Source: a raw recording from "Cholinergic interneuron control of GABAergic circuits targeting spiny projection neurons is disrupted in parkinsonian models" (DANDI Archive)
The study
The authors ask how striatal cholinergic interneurons, which release acetylcholine, act on the GABAergic interneurons that regulate spiny projection neurons, comparing healthy mice with Parkinson's disease models.

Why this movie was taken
It is one of many repeated trials made to measure electrically evoked acetylcholine release in control and Parkinson's-model mice. This is control mouse 2 (male C57BL/6), slice 1, field 4, trial 1: striatum in a live 280 µm sagittal slice, two-photon imaging at 920 nm. GRAB-ACh3.0, a membrane sensor, brightens when it binds extracellular acetylcholine. Left: fluorescence, fixed contrast. Right: dF/F against the 3 s before the pulse, -20% (black) to +150% (white). The field is a disc 50 µm across, 0.13 µm per displayed pixel; black corners and central dot are unscanned. 180 frames, about 0.051 s apart, 0 to 9.196 s; no printed clock. One electrical pulse is logged at 4.95 s, from a bipolar electrode outside the field. Three-frame smoothing slightly blurs timing; the right panel is also strongly smoothed in space, with dim pixels damped. Fine flicker is photon noise. Motion and bleaching are uncorrected. No structures are labelled.

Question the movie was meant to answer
Does the sensor signal change around a single electrical pulse in control striatum, and if so when, where, by how much and for how long?

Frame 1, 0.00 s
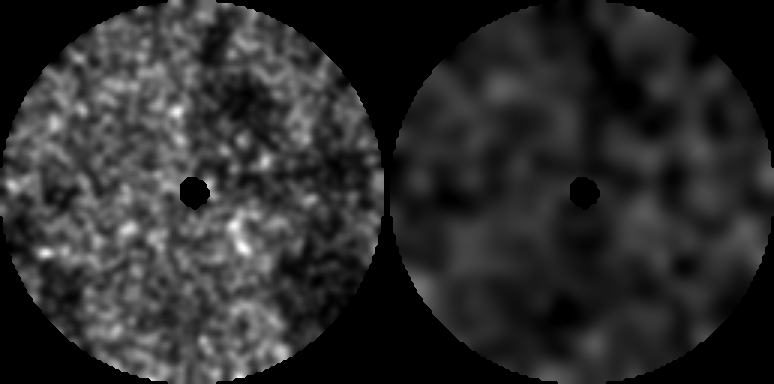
This is living striatal neuropil about 5 s before stimulation, with no evident evoked acetylcholine signal. GRAB-ACh3.0, a muscarinic-receptor-based sensor, sits in the membranes of the cells expressing it and gives the fine, grainy mesh expected of packed dendrites, axons and other thin processes. The dim gaps, some roughly cell-body sized, are probably somata, fibre bundles or vessels with little sensor membrane; nothing here identifies them.

In striatum generally, cholinergic interneurons are only 1-2% of neurons, yet their dense axons reach most of the tissue. Many fire spontaneously, and acetylcholinesterase rapidly clears what they release, so the resting sensor signal may include some ambient transmitter. Acetylcholine acts through nicotinic receptors on some GABAergic interneurons and dopamine axons, and through muscarinic receptors on spiny projection neurons and on cholinergic terminals themselves, where they restrain release.

The pulse should excite cholinergic axons, opening calcium channels and triggering vesicle release; it can also excite glutamate and dopamine fibres. The sensor will report the resulting balance of release and clearance, not the firing of one cell. For now dF/F stays near baseline, and its weak patches are within what photon noise could produce, so they cannot be called spontaneous release.

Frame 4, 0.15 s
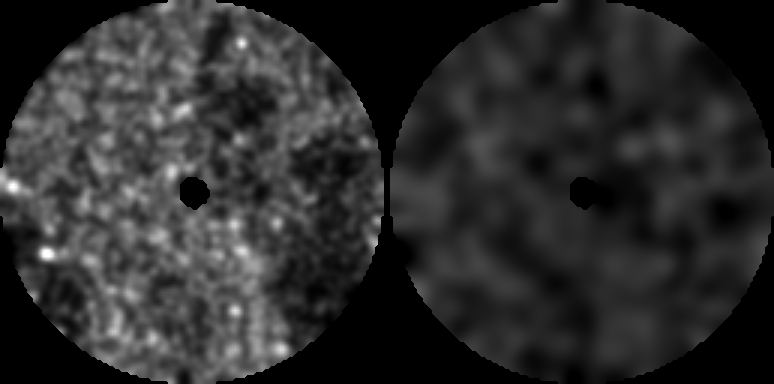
The striatal neuropil stays at rest, with no resolvable change in extracellular acetylcholine over these 150 ms. The faint dF/F patches rearrange without growing or spreading from a fixed site, and neighbouring frames share data through the smoothing, so their brief persistence is what photon noise would give. Cholinergic interneurons commonly fire at a few spikes per second in slices, so some may have fired here. Release from scattered terminals, quickly hydrolysed by acetylcholinesterase, could well stay below what this single trial can detect; a flat signal therefore does not mean silent axons.

The larger dim gaps keep their places, which supports their being real structures poor in sensor membrane rather than noise. A compact bright spot near the edge of the field also persists in every frame. It could be a sensor-rich process or an autofluorescent granule, and its steady brightness gives no sign of local release.

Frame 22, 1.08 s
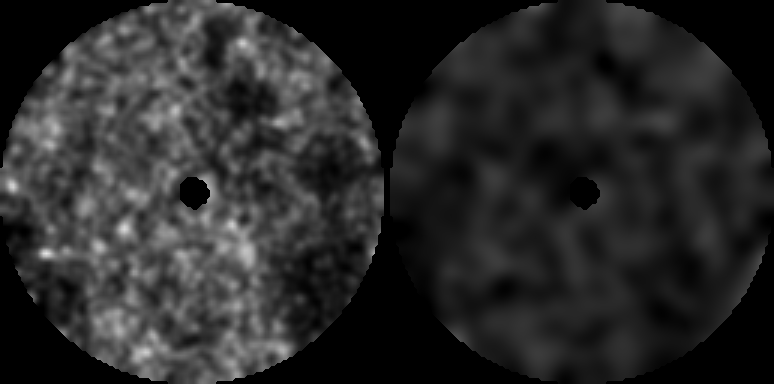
The striatal neuropil remains at rest through the first second, with no detectable rise in acetylcholine anywhere in the field. The weak dF/F patches persist only as long as the temporal smoothing would carry random noise, and are unrelated from about 0.15 s apart; they do not recur in place, grow or spread. GRAB-ACh3.0 has been reported to take 0.9-3.7 s to dim after stimulated release in slices (PMC9363114), so a sizeable release event would be expected to outlast them.

Fluorescence does fall slowly across the whole field, from 4-5% above the later baseline in the first half second to about 1% above it now. A uniform decline soon after illumination begins most simply reflects bleaching; a fall in ambient acetylcholine cannot be excluded, but nothing local or sudden points to one. Tonic cholinergic firing and acetylcholinesterase are therefore probably roughly in balance, beneath a drift this sensor cannot attribute. The sensor-poor gaps keep their places, so the slice has not moved grossly.

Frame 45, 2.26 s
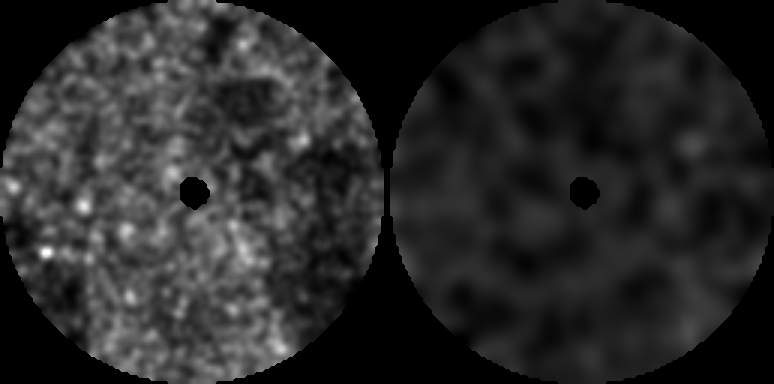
The striatal neuropil is still at rest, and extracellular acetylcholine shows no detectable change up to 2.26 s. The small patch of slightly higher dF/F beside the sensor-poor region is absent about 0.2 s earlier, and similar patches appear elsewhere at other moments, so it reads as noise rather than local release. From about 1.95 s the tissue is inside the window that defines the baseline, so a mean dF/F near zero is now partly built in; only a transient would be informative, and none stands out.

In slices, cholinergic interneurons keep firing on their own but largely out of step, having lost much of the cortical and thalamic input that can synchronise them. Scattered, unsynchronised release of that kind probably continues here, blending into a steady background too small or diffuse to resolve. The pulse should differ by recruiting many axons at once.

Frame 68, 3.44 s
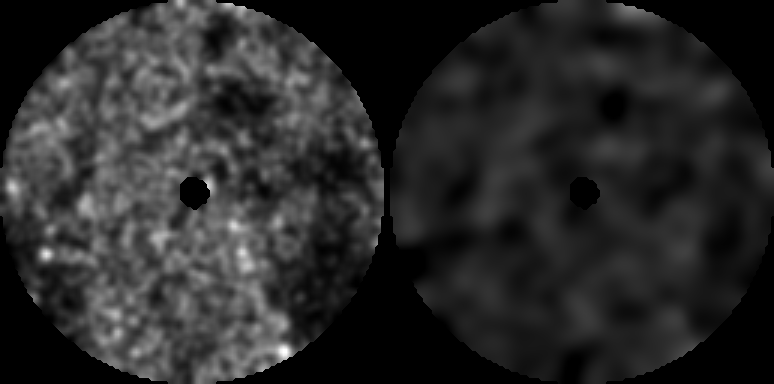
The striatal neuropil is still at rest, with no resolvable rise or fall in extracellular acetylcholine between 2.26 and 3.44 s. Small dF/F dips are as scattered and short-lived as the weak bright patches. The darkest one now, over the sensor-poor gap, is absent about 0.2 s earlier and lies where few photons make the ratio unreliable, so it is not evidence of local transmitter loss.

In behaving animals, cholinergic interneurons can pause together, which would be expected to lower acetylcholine across the tissue. No field-wide dip appears here, although a small one could go undetected if ambient transmitter is already low.

The cholinergic terminals have received no logged pulse so far in this trial. Their releasable vesicles are probably limited mainly by ongoing spontaneous firing and muscarinic autoreceptor restraint, neither of which is measured here. The gaps and the compact bright spot stay in place, again arguing against gross movement.

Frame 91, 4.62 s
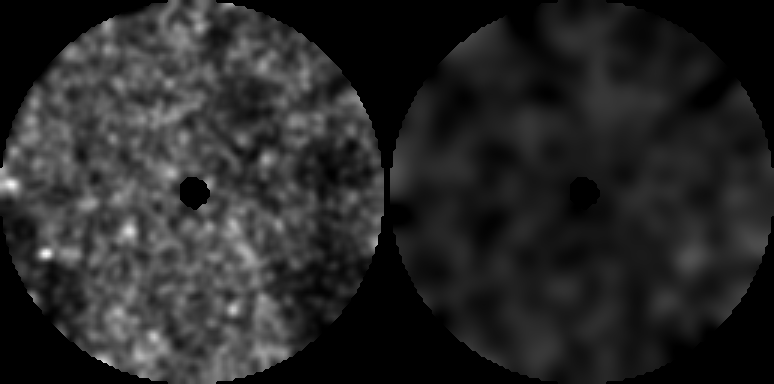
The striatal neuropil is still at rest 0.33 s before the logged pulse, with no resolvable change in acetylcholine between 3.44 and 4.62 s. The brightest dF/F patch now lies at the edge of a large sensor-poor region, where nearby dips appeared from 4.01 to 4.42 s. That reversal, in tissue returning few photons, fits noise better than a terminal releasing transmitter. Three-frame smoothing cannot bring the pulse into this frame.

The cholinergic axons near the electrode therefore probably enter the stimulus with only their ongoing, unsynchronised activity behind them. Between spikes, their calcium channels should be mostly closed and vesicle release low, while acetylcholinesterase keeps any ambient transmitter down. If the pulse recruits many axons together, release should briefly outrun that clearance. A convincing response would rise across many sites at once and outlast these flickering patches, since the sensor is slow to dim.

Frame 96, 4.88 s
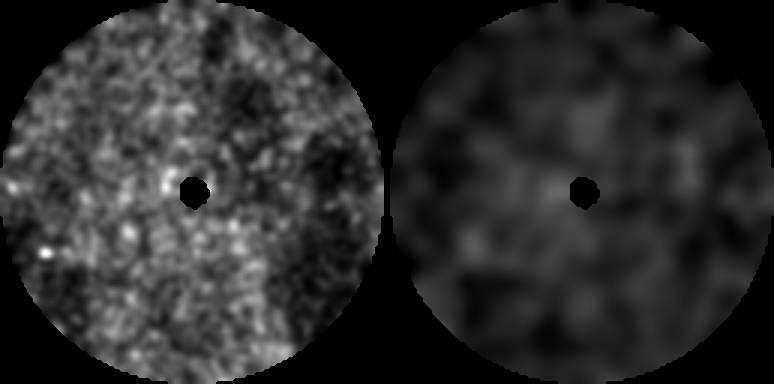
The striatal neuropil is probably showing the first trace of evoked acetylcholine release. Up to 4.83 s dF/F only flickers as before, but at 4.88 s it rises modestly over a broad area in the middle of the field, well beyond the small patches seen earlier, and the raw sensor signal brightens slightly there too.

This apparent lead over the pulse at 4.95 s need not mean spontaneous release: smoothing can mix in the next frame, starting near 4.93 s, during which the pulse arrives. The uneven spread may likewise reflect which parts were scanned after the pulse, so it is not yet a map of release sites.

If so, axons have fired together, calcium has entered their terminals, and vesicles have released acetylcholine faster than acetylcholinesterase can remove it, all within milliseconds. A chance fluctuation or synchronous spontaneous release remains possible; an evoked response should grow and spread in the following frames.

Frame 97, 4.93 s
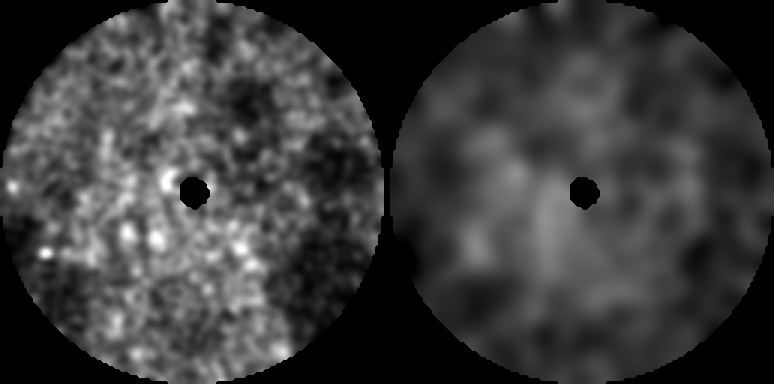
The striatal neuropil is now clearly releasing acetylcholine: the rise suspected at 4.88 s has grown and spread, as an evoked response should and chance flicker did not. GRAB-ACh3.0 signal is up across much of the field, by very roughly 30-50% in the middle and perhaps 60-70% in the strongest patches, while the raw mesh also brightens. Smoothing still includes a pre-pulse frame, so the real onset is probably steeper.

Several separated patches brighten together, with no front crossing the field. That fits an impulse reaching many cholinergic varicosities almost at once, each adding transmitter that diffuses locally. The patchiness may reflect varicosity density, sensor expression or noise; damping of dim pixels makes the weak response over sensor-poor gaps uninformative about release.

Direct axon excitation is the likeliest trigger. Glutamate-driven firing of cholinergic interneurons could add to it, and the sensor's own binding time should keep the signal climbing after release itself has ended.

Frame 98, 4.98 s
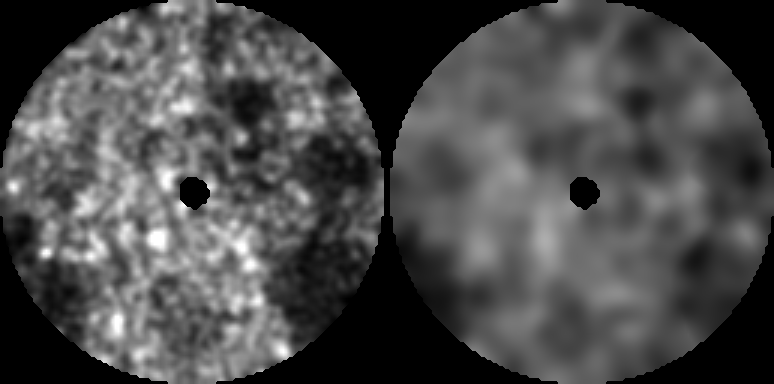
The striatal neuropil now shows elevated acetylcholine across nearly the whole field, with the largest new gain in its outer parts. Sensor-rich tissue near the margin that was up only about 10-20% at 4.93 s now reaches roughly 40%, while the central patches, already bright, rise less, to perhaps 80-90% at their strongest.

This centre-to-edge order is probably not acetylcholine spreading outward. Diffusion alone would carry most molecules only several micrometres in 50 ms, and acetylcholinesterase would shorten that reach. If the disc was scanned from edge to centre, the margin would have been sampled just before the pulse and the centre just after, giving this lag even with simultaneous release. Varicosities throughout the field therefore probably released together.

The strongest patches mostly keep their places, so local differences in release or sensor response may persist beneath the noise. Release itself is probably largely over, with sensor binding and temporal smoothing still contributing to the climb.

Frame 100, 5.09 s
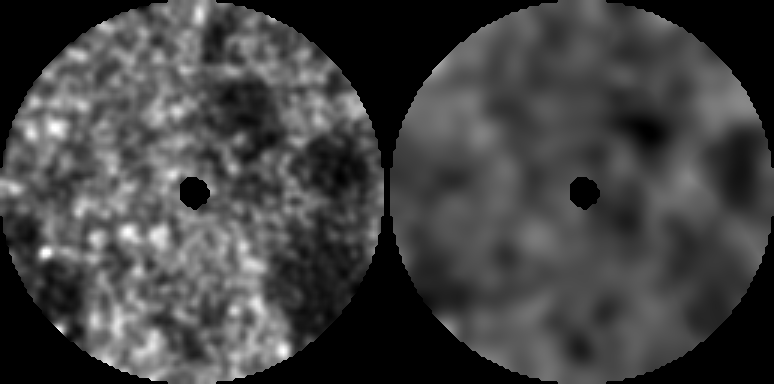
The striatal neuropil has passed its acetylcholine peak and is already clearing it. In the central tissue, GRAB-ACh3.0 signal begins to fall by 5.03 s, from roughly 50% to about 30% at 5.09 s, and the strongest patches fade in place. Sensor-rich tissue near the margin peaks later, at about 43% by 5.03 s, and still averages about 35%, with some patches above 50%. A lag at the margin in both rise and fall fits scan timing better than outward diffusion, because tissue sampled earlier in each frame would look less decayed.

Release has therefore probably ended, with acetylcholinesterase and diffusion now outpacing supply. The sensor-rich tissue as a whole loses about a quarter of its signal between 5.03 and 5.09 s, much faster than the 0.9-3.7 s off-times reported for this sensor in earlier slice work (PMC9363114). Free transmitter must therefore be disappearing quickly. In other striatal slices, inhibiting acetylcholinesterase prolongs this sensor's signal without changing the single-pulse peak in dorsolateral striatum (PMC13449880), which supports hydrolysis as a main limit on it. Signal remains above baseline in most sensor-rich tissue, so clearance or sensor unbinding is incomplete; dark patches over sensor-poor gaps are not evidence of depletion.

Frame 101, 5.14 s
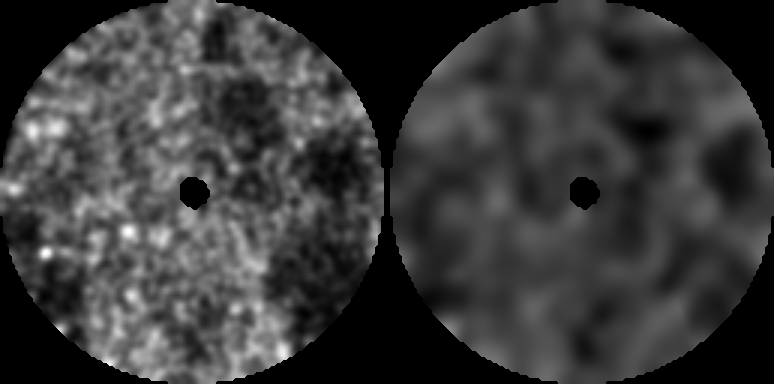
The striatal neuropil is still clearing the evoked acetylcholine, at much the same proportional rate. In the central tissue, GRAB-ACh3.0 signal slips from about 30% at 5.09 s to roughly 20% at 5.14 s, and near the margin from about 35% to 25%, with some patches there still around 40%. The sensor-rich tissue as a whole again loses about 30% of what was left, close to the fraction lost in the step before. The fall in absolute terms is smaller only because less signal remains; this is what a single exponential decay gives, so nothing yet calls for a separate slow phase. Removal of free transmitter and the sensor's unbinding both shape that rate, and this trace cannot separate them.

Several patches that stood out at 5.09 s have faded and others look brighter, but these differences are now about the size of the flicker, so they are not evidence of renewed release. No second field-wide rise follows, so this trial gives no sign of a large delayed burst of cholinergic firing so far. Free acetylcholine probably falls before the sensor does, so nicotinic receptors on GABAergic interneurons may see a briefer pulse than this trace suggests.

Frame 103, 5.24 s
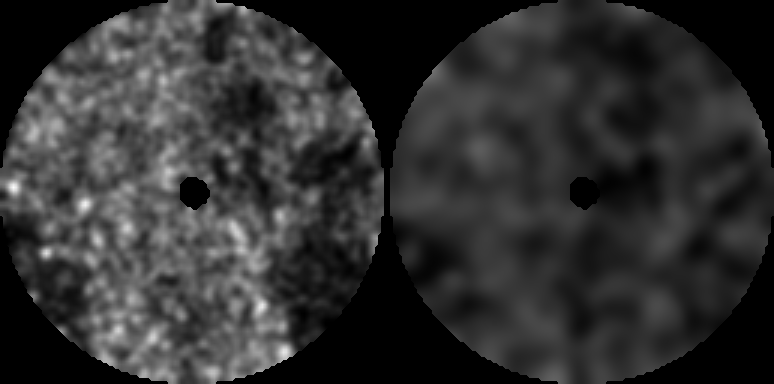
The striatal neuropil is clearing most of the remaining evoked acetylcholine signal. About 0.3 s after the pulse, GRAB-ACh3.0 in the central tissue has slipped from roughly 20% to near 10% or less, while sensor-rich tissue near the margin has fallen from about 25% to 10-15%. The gap between them narrows as both decay, as a fixed scan lag would produce, although slightly slower clearance at the margin is also possible.

With no renewed field-wide rise, most terminals have probably returned to ongoing, unsynchronised release. Acetylcholinesterase has likely removed most of the evoked free transmitter, leaving sensor unbinding to shape much of what remains. Muscarinic autoreceptors could now be restraining further release, but a single pulse cannot test that.

The dark patch that develops beside the unscanned centre lies partly over weakly labelled tissue and is no deeper than earlier noise dips, so it does not show local acetylcholine falling below its resting level.

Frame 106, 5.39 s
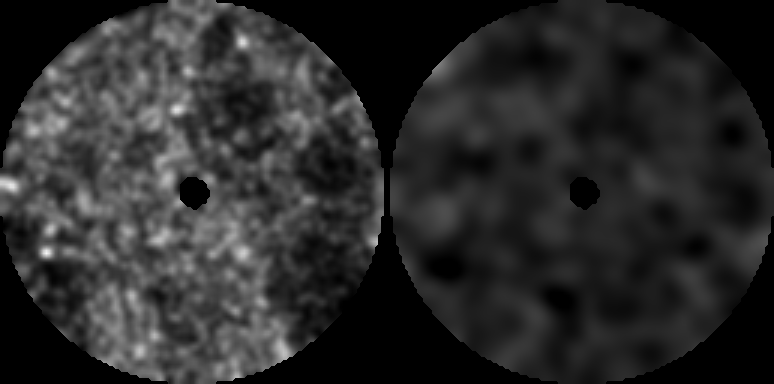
The striatal neuropil has cleared nearly all of the evoked acetylcholine signal 0.44 s after the pulse. GRAB-ACh3.0 signal slips from about 10% to within a few percent of baseline in the central tissue, and from 10-15% to only about 2-4% in sensor-rich tissue near the margin. The decline is smooth, and centre and margin no longer differ beyond the flicker, leaving little evidence for lastingly slower clearance at the margin.

The dark patch beside the unscanned centre fills in by 5.34-5.39 s, supporting the noise reading. A weak bright patch near it at 5.29-5.34 s also fades, within the span of the smoothing, so it need not be renewed release.

Acetylcholinesterase and diffusion have probably returned free transmitter close to its ambient level, with a last fraction of sensor still unbinding. Ongoing terminal firing may have resumed, but release that small would be hidden. No undershoot appears across the field, so this trial gives no sign of a large synchronised pause in release so far.

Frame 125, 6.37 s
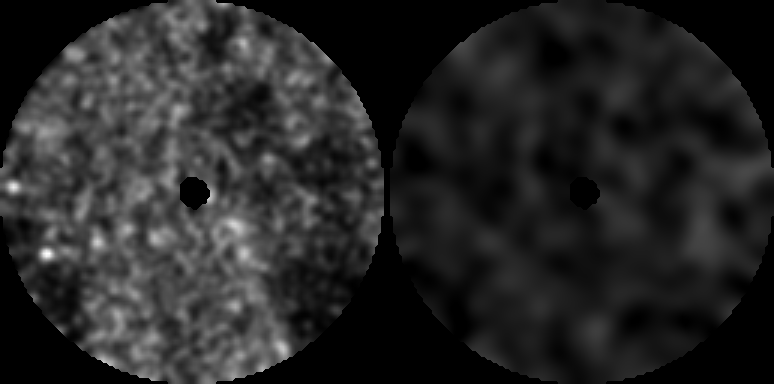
The striatal neuropil has returned to rest, with the evoked acetylcholine signal no longer separable from baseline. Relative to the slow pre-pulse decline, a remnant of about 2% is still suggested across the field at 5.6-5.9 s, and it is gone by 6.37 s. The response stood clear of the flicker for about half a second, with this faint tail lasting perhaps until 0.9 s after the pulse; free transmitter probably cleared sooner, leaving sensor unbinding to shape the end.

In other work, cholinergic interneurons often pause after synchronous activation, partly through dopamine D2 receptors and their own potassium currents. The tissue now sits about 2-3% below the baseline average, but that is close to where the steady decline seen before the pulse would have carried it. Bleaching therefore explains the deficit without a pause, and no dip followed by recovery marks one.

The weak patch over the sensor-poor region is not a sustained rise at one site and lies where photons are few, so it does not show renewed release. The gaps keep their places, so tissue movement is unlikely to explain the return.

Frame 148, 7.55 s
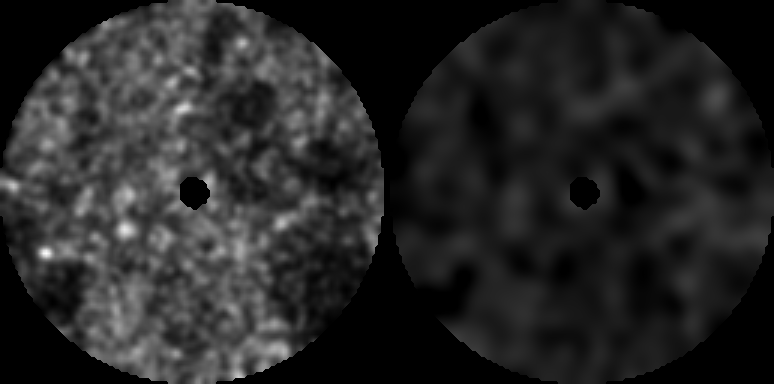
The striatal neuropil stays at rest from 6.37 to 7.55 s, about 1.4 to 2.6 s after the pulse, with no resolvable second rise in acetylcholine. The weak GRAB-ACh3.0 patches, including those beside the unscanned centre and near the margin now, are no larger than the pre-pulse flicker and do not grow or spread, so they are not evidence of local release.

The tissue lies about 3-4% below the baseline average, with no recovery across the field. Its slow fall roughly continues the decline that was under way before the pulse, as bleaching would. A cholinergic pause is a poor fit: the classic pause lasts about 200 ms (PMC5670143), and lost transmitter should then return.

A quiet sensor does not mean the terminals have fully reset. Release could still be depressed, through fewer releasable vesicles or muscarinic M2/M4 autoreceptors, which inhibit the calcium channels that drive it (PMC6587740). Only a second pulse would reveal that.

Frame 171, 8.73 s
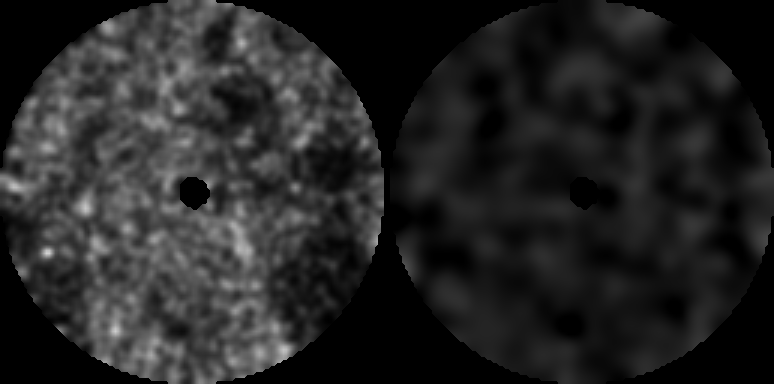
The striatal neuropil stays at rest from 7.55 to 8.73 s, up to 3.8 s after the pulse, with no resolvable late release of acetylcholine. A GRAB-ACh3.0 patch beside the unscanned centre at 7.96 s is gone by 8.12 s, and dips nearby are just as brief, so neither marks local release or a pause.

The signal sits about 4-5% below the baseline average, without recovery. This is close to what the slow pre-pulse decline predicts for so late a time, so bleaching explains it more simply than prolonged cholinergic silence, though this trial cannot exclude slightly weaker tonic release.

This control tissue therefore gave one brief, field-wide acetylcholine transient and no resolvable later rise. Clearance by acetylcholinesterase probably kept it short, so any nicotinic drive to GABAergic interneurons was likely brief too. Their firing, and any inhibition they passed to spiny projection neurons, is not measured here and could have followed a different time course.

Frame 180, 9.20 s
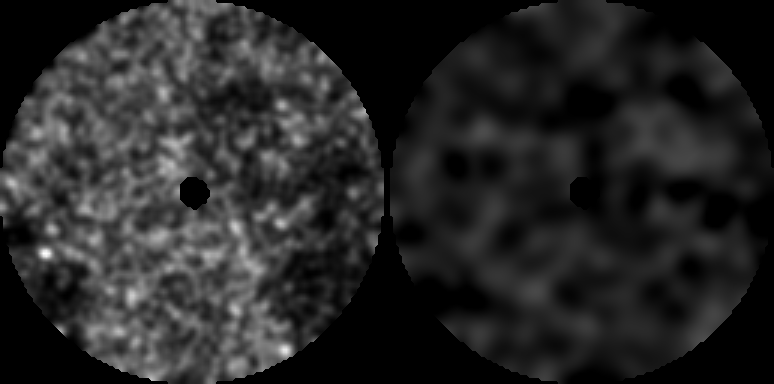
The striatal neuropil is still at rest when the recording ends, about 4.25 s after the pulse, with no resolvable field-wide return of acetylcholine. A weak GRAB-ACh3.0 patch between sensor-poor regions strengthens from 9.14 to 9.20 s. These neighbouring frames share smoothed data, though, and the last one probably averages fewer frames, which would explain why both bright patches and dips stand out more across the field. Small local release cannot be excluded, because no later frame shows whether the patch lasts.

The tissue as a whole ends about 4% below the baseline average, in line with the slow decline already present before the pulse, so the evoked transient has not been followed by a sustained change in ambient acetylcholine that this sensor can resolve. Tonic cholinergic firing and acetylcholinesterase have probably settled back into rough balance, although bleaching could hide a small shift. One control trial cannot show how consistent this brief release is, or how Parkinson's-model tissue differs.

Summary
Striatal cholinergic axons can release acetylcholine through much of the neuropil, where acetylcholinesterase and diffusion clear it; GRAB-ACh3.0 reports the balance. From 0 to 4.83 s the tissue was at rest, with noise-like flicker on a slow field-wide decline that is probably bleaching. Unsynchronised tonic release probably continued below detection.

The pulse at 4.95 s probably fired many cholinergic axons together, opening calcium channels and triggering vesicle release. Signal rose faintly at 4.88 s, an apparent lead that temporal smoothing can explain, then clearly at 4.93 s. By 4.98 s acetylcholine was elevated across nearly all sensor-rich tissue. The centre led the margin by about one frame, as scan order with near-simultaneous release from many varicosities would produce; no spreading front is needed.

Central signal was falling by 5.03 s. From then the field lost roughly 30% of its signal per frame, a near-exponential decay with a time constant of about 0.16 s, and was within a few percent of baseline by 5.39 s. A remnant of about 2% faded over about 5.5-5.9 s. No later field-wide release or clear pause followed through 9.20 s. Any effect on GABAergic interneurons or spiny projection neurons was not measured.

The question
Yes: this control striatum shows one brief, field-wide sensor increase around the pulse. The movie answers this clearly for the presence, average size and approximate duration of the response, and partly for its exact onset and map. The rise is evident at 4.93 s and broadest at 4.98-5.03 s, against transient-free frames through 4.83 s. Sensor-rich tissue averaged about 44% at its peak, probably nearer 50% without smoothing, with the strongest patches 80-95%. Signal was mostly gone by 5.39 s and unresolvable after about 5.9 s. Sensor-poor gaps are uninformative. A later trial of the same field gave nearly the same response (about 48%, with the same decay), so it is repeatable here. Without a release-blocked control the movie cannot prove that all the signal is acetylcholine, and it does not address Parkinson's-model tissue.

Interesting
1. The patchiness of the response is probably a property of the tissue. Part of the pattern at 4.98 s is still present at 5.14 s, in frames sharing no smoothed data, and it recurs in a later trial of the same field once a shift of about 3 µm is corrected (correlation about 0.7, against about 0.1 for a different field). Noise and scan timing cannot produce that. Whether it maps dense or high-release varicosities or uneven sensor response is open. Confidence is moderate that it is stable, low on cause. Normalising to a saturating acetylcholine response and labelling cholinergic axons would test this.

2. The signal fell with a time constant near 0.16 s, much faster than off-times of 0.9-3.7 s reported for this sensor in earlier slice work (PMC9363114), and one exponential describes nearly all of the fall. Free transmitter must therefore be removed quickly; in other striatal slices, acetylcholinesterase inhibition prolongs the signal (PMC13449880). Confidence is high in the fast fall, low in how much is clearance and how much unbinding. Unsmoothed faster scans, partial acetylcholinesterase inhibition and a non-binding sensor would separate these.

3. No dip and recovery followed the transient. The late signal ended about 4% below baseline, close to what the slow pre-pulse decline predicts, so bleaching is enough to explain it. The pulse may not have caused a large local pause, or ambient acetylcholine may be too low to reveal one. Confidence is moderate that the deficit is drift, low on whether firing paused. Cell-attached cholinergic recordings, no-pulse trials and D2 blockade would help.

